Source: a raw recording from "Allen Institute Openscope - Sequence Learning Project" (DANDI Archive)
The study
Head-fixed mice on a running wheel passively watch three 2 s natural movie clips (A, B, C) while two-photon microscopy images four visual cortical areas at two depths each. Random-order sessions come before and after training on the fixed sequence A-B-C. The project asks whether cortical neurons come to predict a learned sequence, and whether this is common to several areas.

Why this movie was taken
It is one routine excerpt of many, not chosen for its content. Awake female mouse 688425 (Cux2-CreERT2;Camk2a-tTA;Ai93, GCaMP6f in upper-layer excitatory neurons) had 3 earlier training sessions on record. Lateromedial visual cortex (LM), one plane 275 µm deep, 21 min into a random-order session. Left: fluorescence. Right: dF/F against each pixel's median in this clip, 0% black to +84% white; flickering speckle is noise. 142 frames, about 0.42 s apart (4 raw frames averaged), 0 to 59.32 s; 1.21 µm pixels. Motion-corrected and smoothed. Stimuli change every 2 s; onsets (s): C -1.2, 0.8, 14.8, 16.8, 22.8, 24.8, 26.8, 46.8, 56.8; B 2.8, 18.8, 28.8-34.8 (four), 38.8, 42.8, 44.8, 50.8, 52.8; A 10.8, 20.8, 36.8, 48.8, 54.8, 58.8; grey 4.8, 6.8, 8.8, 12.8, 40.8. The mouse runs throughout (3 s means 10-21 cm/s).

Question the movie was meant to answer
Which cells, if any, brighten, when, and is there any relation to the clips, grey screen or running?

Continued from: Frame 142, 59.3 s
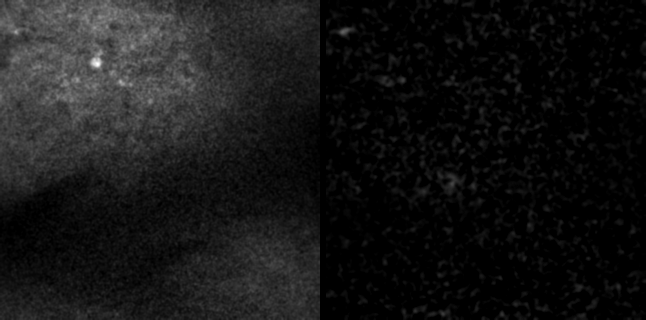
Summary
Upper-layer excitatory neurons in LM fired sparsely, with small groups taking turns. Spikes let in calcium, and GCaMP6f reported it as brief rises that usually faded within about a second. One persistently bright neuron behaved differently. In unbroken grey it burst at 5.9-6.3, 7.2 and 8.8-9.3 s, filling about 100 µm of dendrite with calcium. A small reload followed at 14.7-15.1 s, at the end of the next grey, and its soma took until about 22 s to recover. Another burst at 42.9 s, at the change from grey to B, cleared in under two seconds. Other cells fired at set moments of one clip, probably driven by its content through the visual pathway. One glowed late in all nine Cs, another more strongly but in only six. One fired late in four of five As (12.6, 22.7, 38.7, 56.8 s), and one late in B from 34.5 s on. Different cells marked early C and the middle of B. By 59.3 s activity was nearly silent again.

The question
Individual cells brighten, and several are clearly related to the clips. The best is a weak cell that responded 1.6-1.8 s into every C (48.4 s is a good example) and late in no other stimulus. A strong cell repeated late in C at 2.5, 16.4, 18.5, 26.1, 28.2 and 48.4 s but missed three Cs. The late-A cell missed 50.5 s and fired once in B, at 45.0 s. The late-B cell fired at 34.5, 36.6, 44.6, 46.7, 52.6 and 54.7 s, and was nearly silent in the first four Bs. Each exceeds what shuffled clip labels give, but these cells were picked from many and trials are few. More cells were active during C than during other stimuli. Grey is related to the bright neuron: all five grey slots held a burst or ended in one. In another recording a week earlier (rec_16015292), the same neuron brightened in five of six complete grey slots with the mouse still, so running is not needed. Running speed, known only in 3 s means, showed no clear relation to the number of active cells. Silence does not exclude single spikes, many of which go undetected in this mouse line (PMC8060029). Learned prediction is not addressed.

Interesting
1. The bright neuron fires with grey in two recordings a week apart. It may be suppressed by movie content and released when the screen is blank, or respond to the grey level itself. Its bursts at 14.7 and 42.9 s could instead mark the switch from grey to a clip. I am fairly confident of the link to grey, not of the cause. Varying grey duration and luminance would separate these.

2. Its soma recovered over several seconds after the early bursts, but in under two after the one at 42.9 s, and its dendrites darkened before its soma. Large calcium loads may outlast clearance, or sparse spikes may have continued; the reload at 14.7 s shows that some did. Simultaneous electrical recording and imaging would settle this.

3. Timing within a clip repeats while response size varies widely. The late-B cell grew over the minute, and two cells that fired together 1.0 s into B at 3.8 s did so again at 35.8 s but in none of the other Bs. Content may set when a cell can fire and brain state whether it does. In mouse primary visual cortex, movie responses likewise keep their timing while their gain changes across weeks (PMC8397750). Confidence is moderate. Many repeats with pupil and running recordings would test it.

